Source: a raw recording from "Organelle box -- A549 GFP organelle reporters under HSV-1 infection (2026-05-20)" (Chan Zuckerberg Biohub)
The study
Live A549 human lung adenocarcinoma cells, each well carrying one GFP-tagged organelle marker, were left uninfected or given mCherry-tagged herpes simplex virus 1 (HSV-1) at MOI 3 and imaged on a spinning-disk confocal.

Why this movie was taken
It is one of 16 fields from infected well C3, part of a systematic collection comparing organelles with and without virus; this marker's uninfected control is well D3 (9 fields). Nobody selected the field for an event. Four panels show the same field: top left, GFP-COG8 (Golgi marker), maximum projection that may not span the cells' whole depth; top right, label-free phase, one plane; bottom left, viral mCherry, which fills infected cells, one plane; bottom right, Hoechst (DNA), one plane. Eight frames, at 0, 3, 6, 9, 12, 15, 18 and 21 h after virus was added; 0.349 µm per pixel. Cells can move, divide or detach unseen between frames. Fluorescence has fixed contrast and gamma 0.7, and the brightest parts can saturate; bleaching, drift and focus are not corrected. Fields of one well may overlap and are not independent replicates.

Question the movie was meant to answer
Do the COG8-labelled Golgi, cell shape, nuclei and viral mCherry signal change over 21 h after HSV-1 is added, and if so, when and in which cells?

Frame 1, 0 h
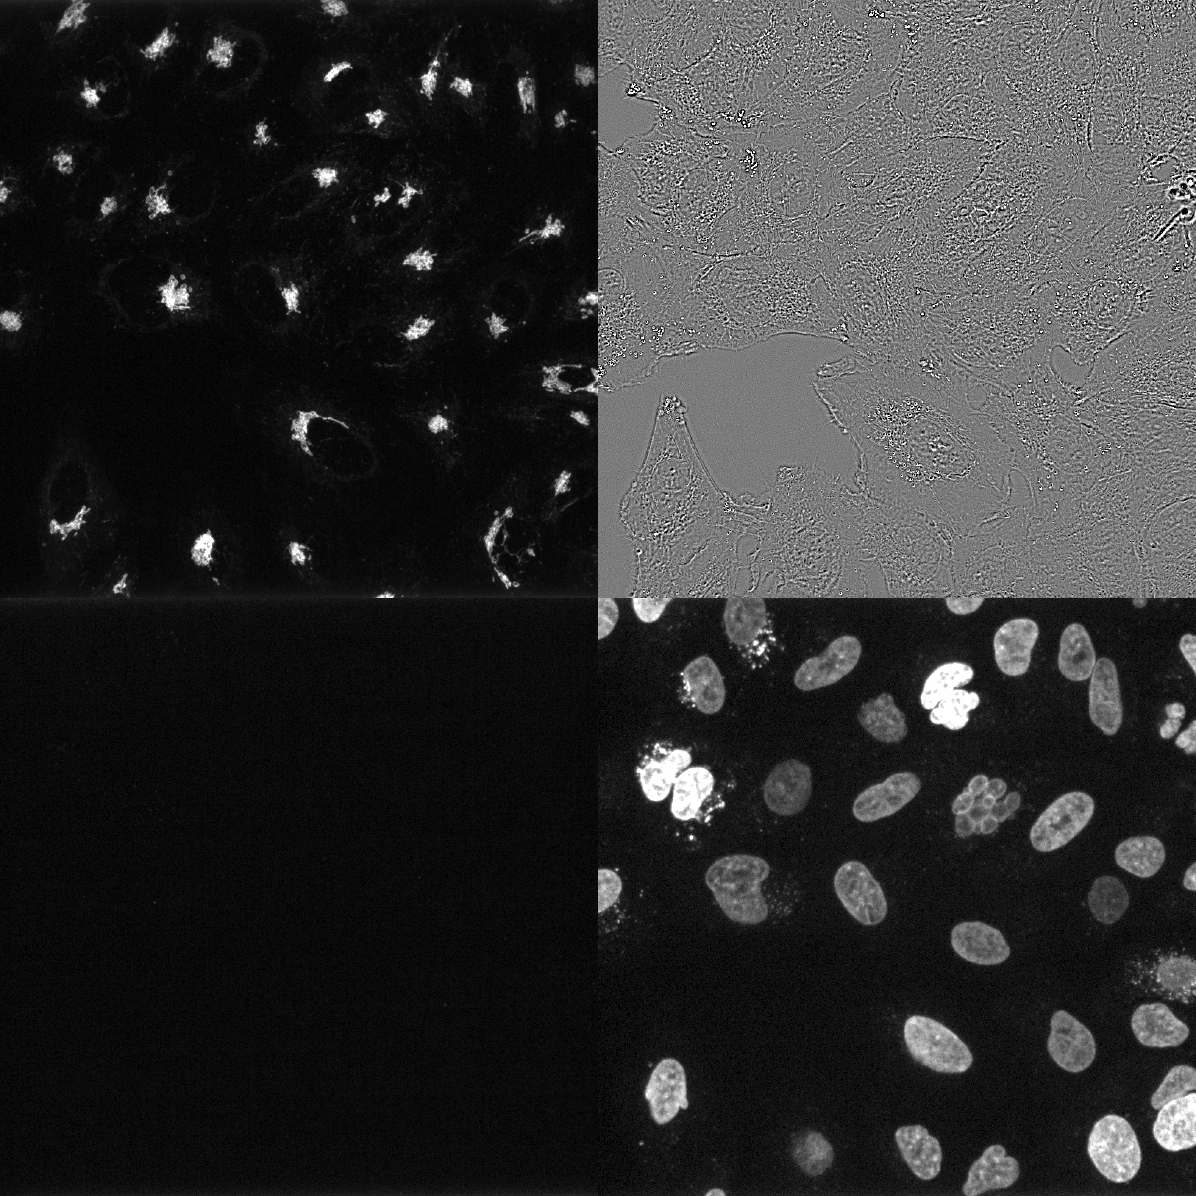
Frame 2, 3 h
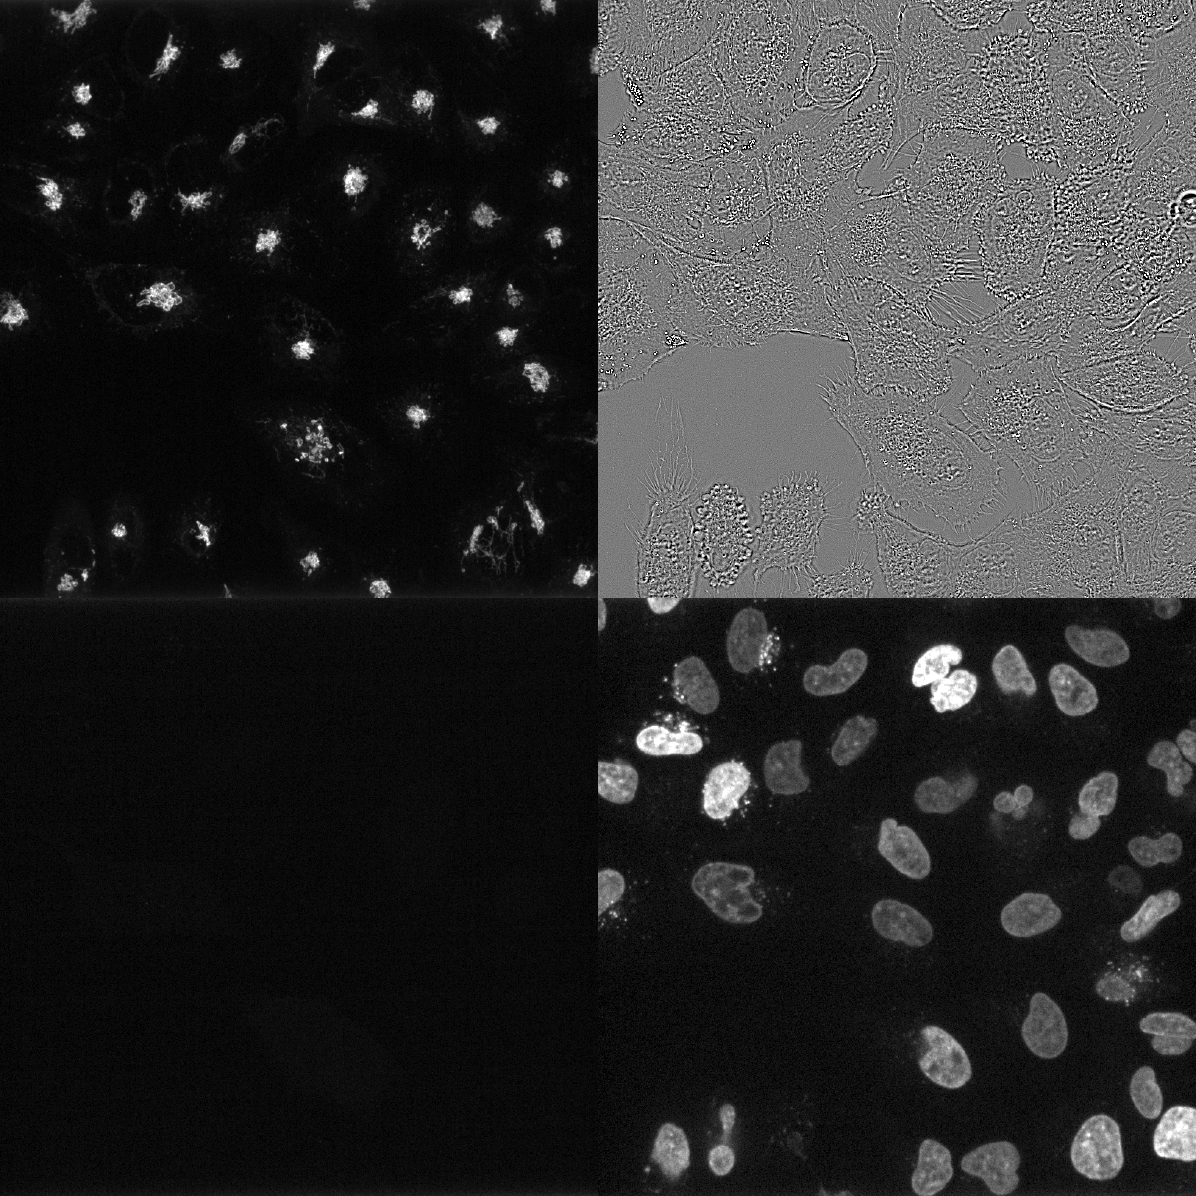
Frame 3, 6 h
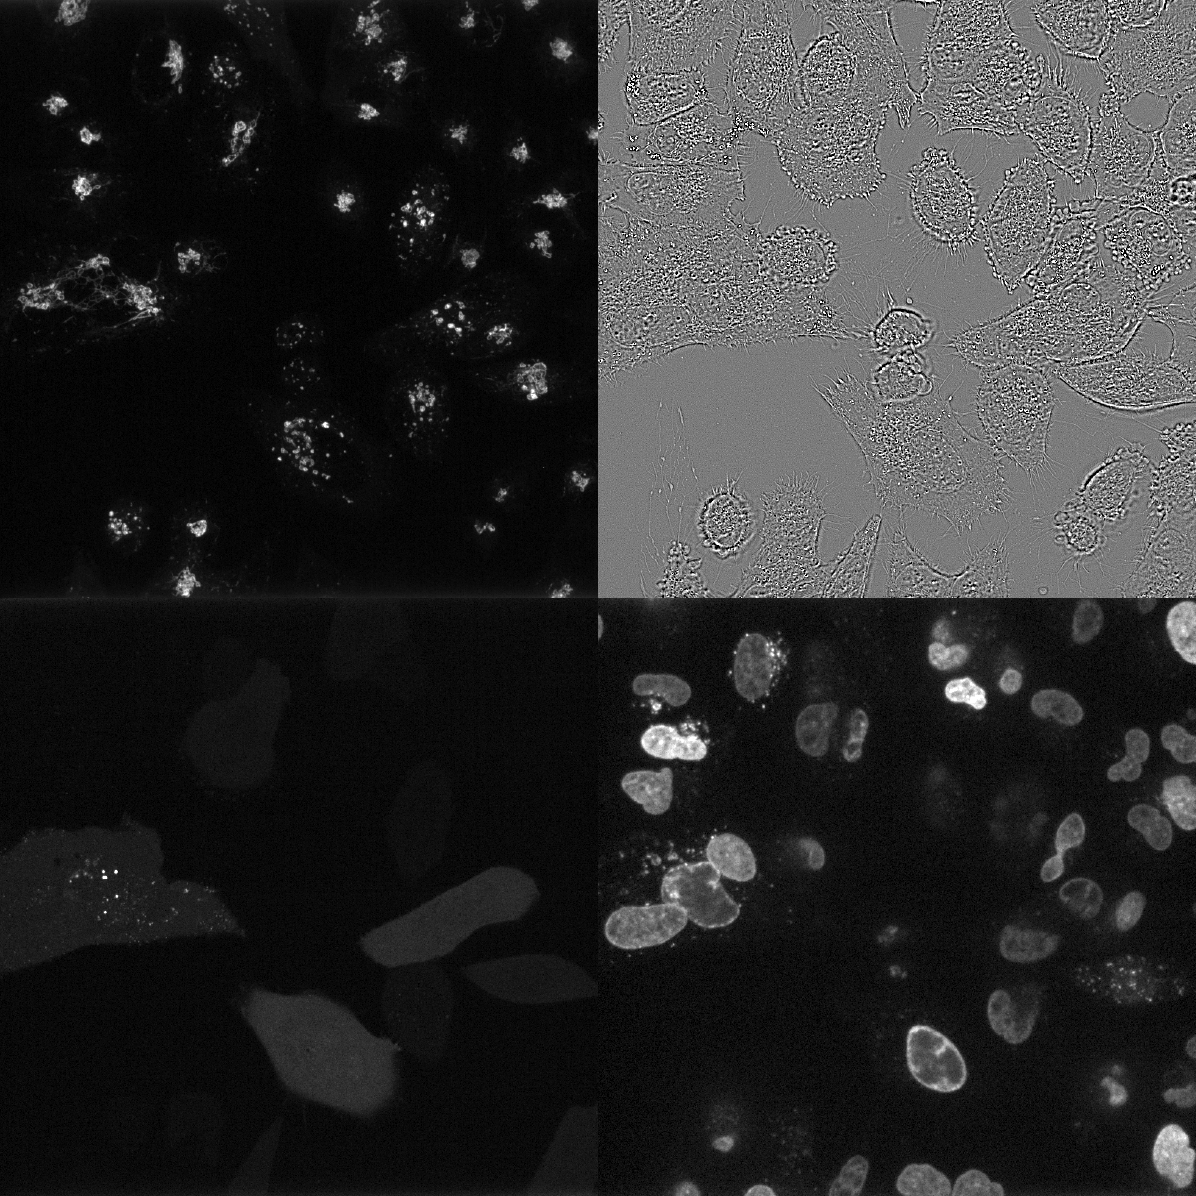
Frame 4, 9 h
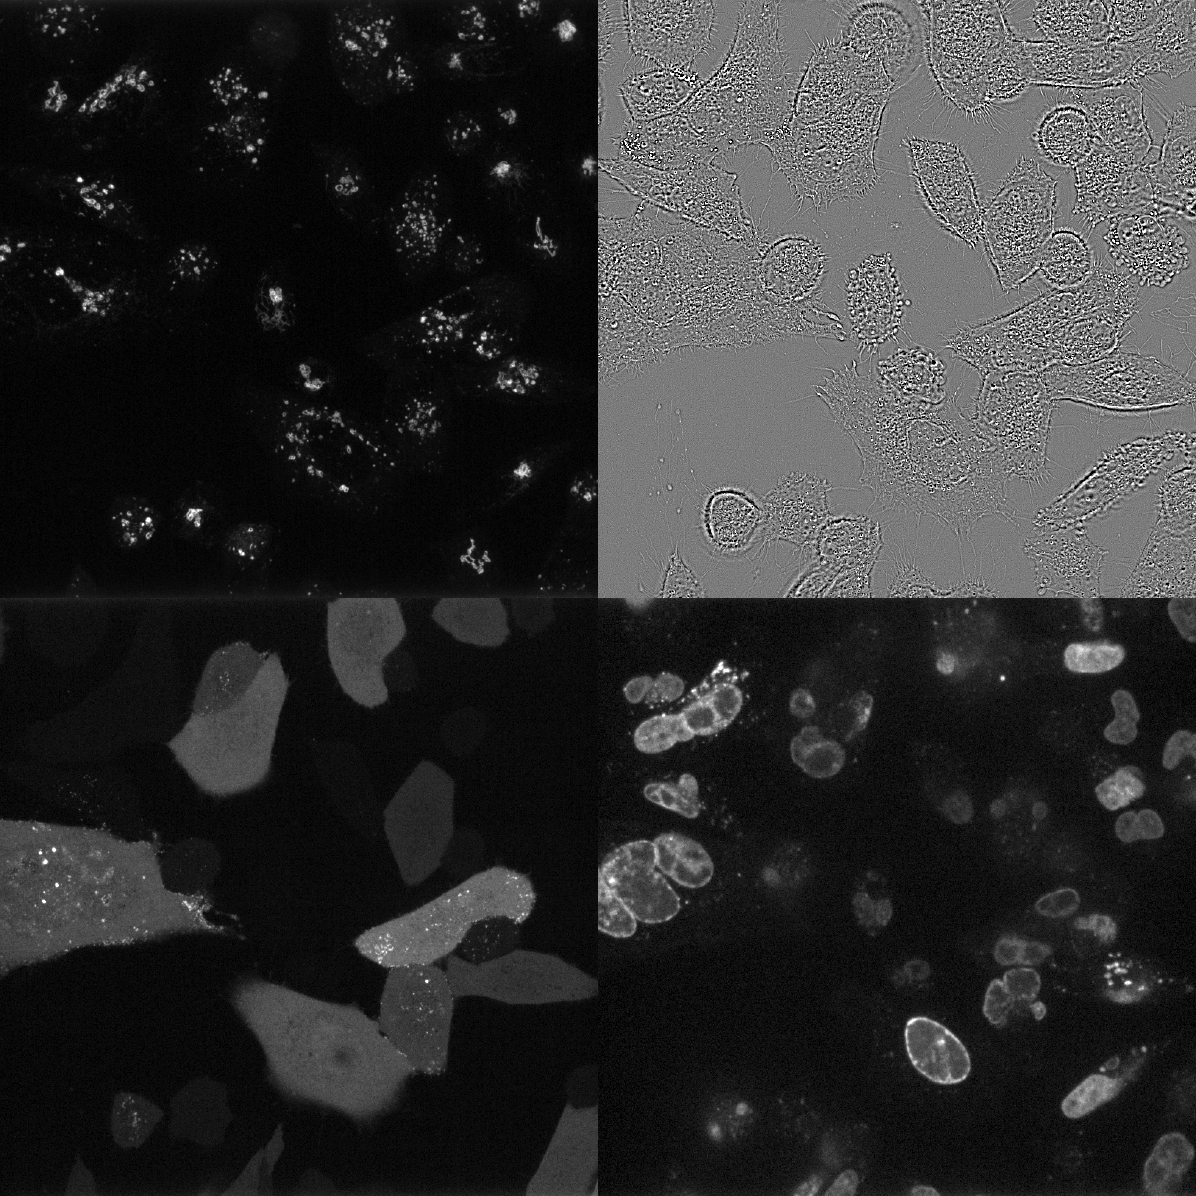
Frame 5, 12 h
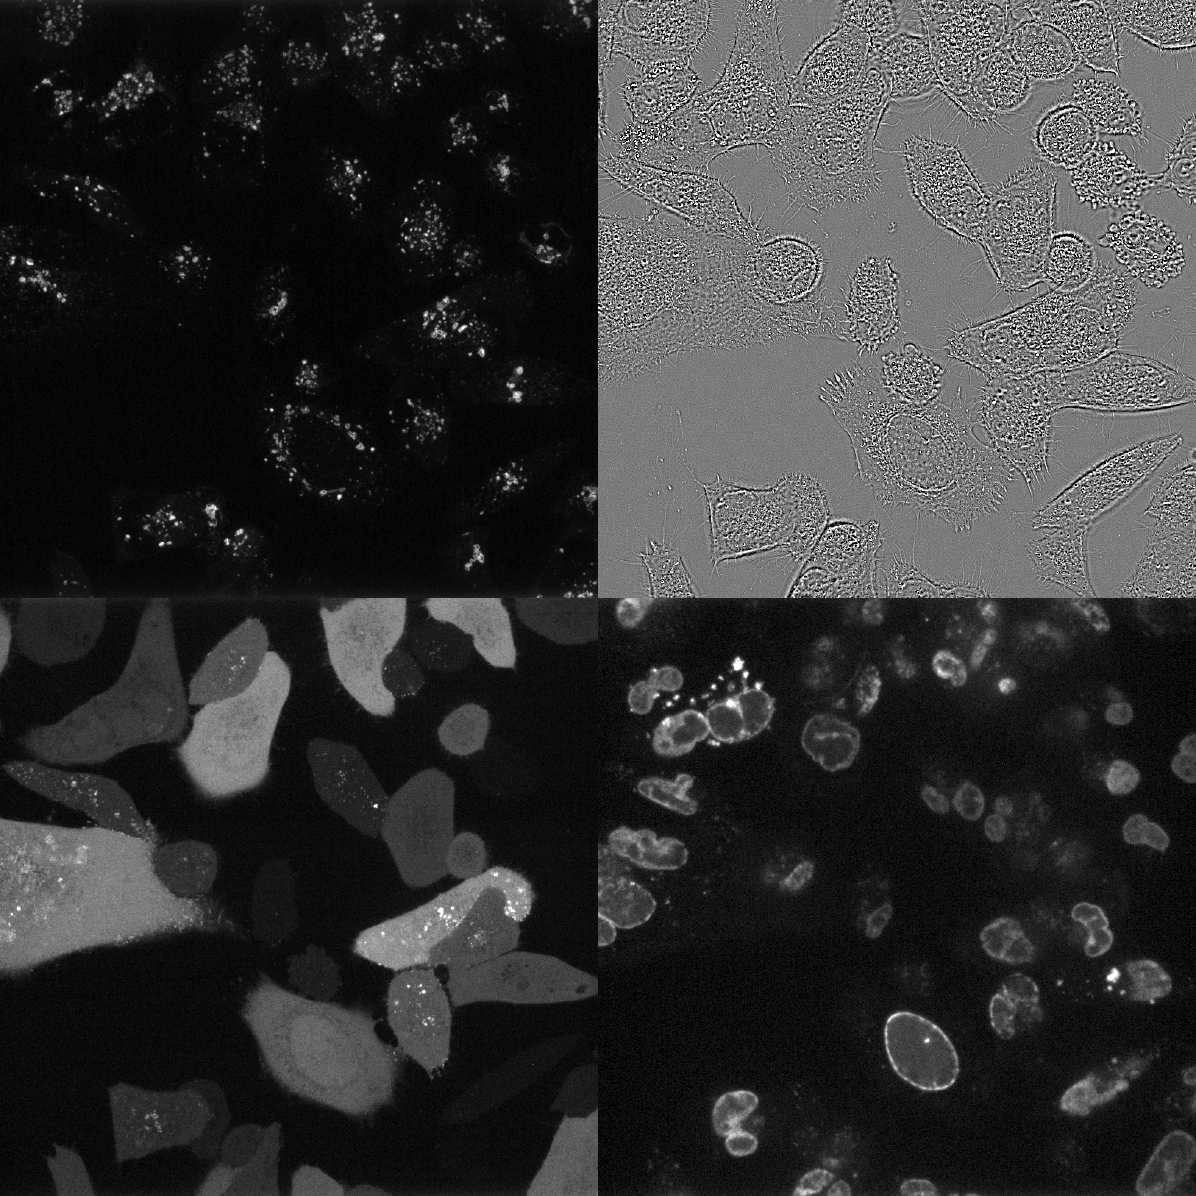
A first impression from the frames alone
Candidate cell fusion between 3 and 6 h. Seen: trace mCherry surrounded one nucleus and one Golgi at 3 h; at 6 h one evenly filled outline contains three abutting nuclei and a Golgi net bridges two clusters. Established: wild-type HSV-1 rarely fuses cells. Inference: early local virus-driven fusion, before most cells express strongly. Very faint 3 h signal makes the earlier boundary uncertain, and overlap or a pre-existing multinucleate cell are alternatives.

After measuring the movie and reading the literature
Neighbouring herpes-infected cells appear to fuse within six hours
Between 3 and 6 hours after herpes simplex virus was added, one lung cell that had just begun making the viral red protein appears to have merged with its neighbours into a single cell with three nuclei and a joined Golgi network, and one other field shows a similar merger three hours later.

What could not be tested comes first. There is no membrane marker, no frame between 3 and 6 h, and no cytoplasmic dye in the uninfected wells, so membrane opening is inferred and the virus as cause is untested.

What is seen is one event in the main movie. At 3 h the cell with the lobed nucleus is among the first to make viral mCherry: 11.09±0.06 grey levels against 9.07±0.07 in the left neighbour and 8.98±0.04 in the empty gap. The signal fills an outline with one nucleus and one compact Golgi. The left neighbour has its own nucleus and Golgi; a phase border is clear above but not to the left.

At 6 h one sharp outline, about 2,930 µm² and cut by the image edge, holds three abutting nuclei with mCherry of 42.6, 44.8 and 40.4. Lines across it show no step larger than 1.28-fold; touching pairs that stay separate give 1.33 to 6.15. The margin is narrow because one unfused pair is nearly matched in brightness, so I rely on the combination of evidence. Three Golgi clumps are joined by a fine reticulum that has largely become puncta by 9 h. Only the lobed nucleus has strongly marginated chromatin at 6 h (2.98 against 1.61 and 1.42), as if nuclei at different stages of infection had just been pooled.

A clear similar event occurs in 1 of 3 further infected fields. In C3_7 three nuclear groups, with three Golgi and phase borders at 6 h, become one even outline with clustered nuclei and one Golgi at 9 h. Three other cells are candidates only. Fusion is not the rule: 1 of 3 cells above threshold at 3 h was in a syncytium at 6 h. Nothing similar was seen in two uninfected fields, a weak negative.

Could the data processing produce this? The GFP projection could make stacked Golgi look joined. It could not produce the even mCherry or the abutting nuclei, which come from single planes. The 3 h spacing hides the moment of merging. Fixed contrast and gamma do not create the 3 h difference.

I put fusion at about 87% and virus-driven fusion at about 75%. HSV-1 syncytia are textbook. The nearest paper opened, PMC5962101, says fusion is rare in HSV-1 infection unless syncytial mutations or salubrinal act; PMC12499918 shows gK mutants fusing cells apparently on entry. The record gives no strain or genotype. This is a new case of a known kind; the joined Golgi net, in one cell, is the only part not found in print. Its use is practical: Golgi and nuclear measurements in this well include some likely polykaryons.

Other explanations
Pre-existing multinucleate cell (about 6%): binucleate-looking cells exist in the line (C3_5 at 3 h). Against: at 3 h the positive outline holds one nucleus and the left neighbour is at background.
Overlap of one infected cell with neighbours, or separate cells of equal brightness (about 6%): against, no internal edge (1.08-1.28), three nuclei within 11%, a Golgi net spanning the clumps. For, one unfused pair in C3_2 is nearly as equal (1.13; edge 1.33), and the GFP projection could superimpose Golgi of stacked cells.
Failed division (about 1%): would need three large nuclei from one cell in 3 h; no mitotic figure there at the sampled frames.
Display or noise artefact (<1%): cell-shaped 3 h contrast of many standard errors; not saturated over the measured regions at 6 h.
Fusion real but not caused by virus: not excluded; no usable fusion readout in the uninfected wells.

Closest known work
Nearest: PMC5962101 (opened at passages): says fusion is rare in HSV-1 infections; salubrinal or Syn mutations cause syncytia in Vero, scored in fixed cells at 12-24 h. Same: HSV-1 polykaryons at MOI 0.5-3. Differs: here A549, no drug mentioned in the record, live, by 6 h, Golgi seen.
PMC12499918 (opened at passages): gK mutants form syncytia apparently on entry, with DNA replication blocked; high MOI gives little in the other mutants. Same: allows early fusion. Differs: Vero, mutants, no live Golgi in the passages read.
PMC10675736 (opened at passages): strain HB94 readily forms syncytia, HN19 much less. Differs: syncytium assay in Vero at 24 h, fixed.
Abstracts only: PMC10892784, PMC1779275, PMC3003269 (hyperfusogenic ANG strains, fusion from without); PMC5572415, PMC6992570 (HSV-1 perturbs Golgi; no fusion in abstracts).
Left as new: live sight of Golgi clumps joined by a net in an early HSV-1 polykaryon, seen in one cell.

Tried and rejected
Results against or not usable: C3_7 left cell fails the edge test (1.51), so it is only a candidate. Two of three early-positive cells did not become syncytia by 6 h. Golgi length is not specific (spindle cell 58 µm) and edge-of-frame background gave spurious large objects. Equal brightness alone is weak (C3_2 pair 1.13).
A late main-field pair (x 400-530, y 340): ratio narrows from 2.5 at 12 h to 1.3 at 21 h, but a step remains and the dim cell was already rising; not counted.
The fixed 3 h threshold is strict: two fainter cells seen in the smoothed image (near 415,225 and 525,295) fall below it, so the 1 of 3 is a rough denominator.
Not possible: tracking the donor of the upper nucleus; content mixing in controls; membrane marker. Nuclear-cluster counts in controls not done because lobed, overlapping nuclei segment unreliably.

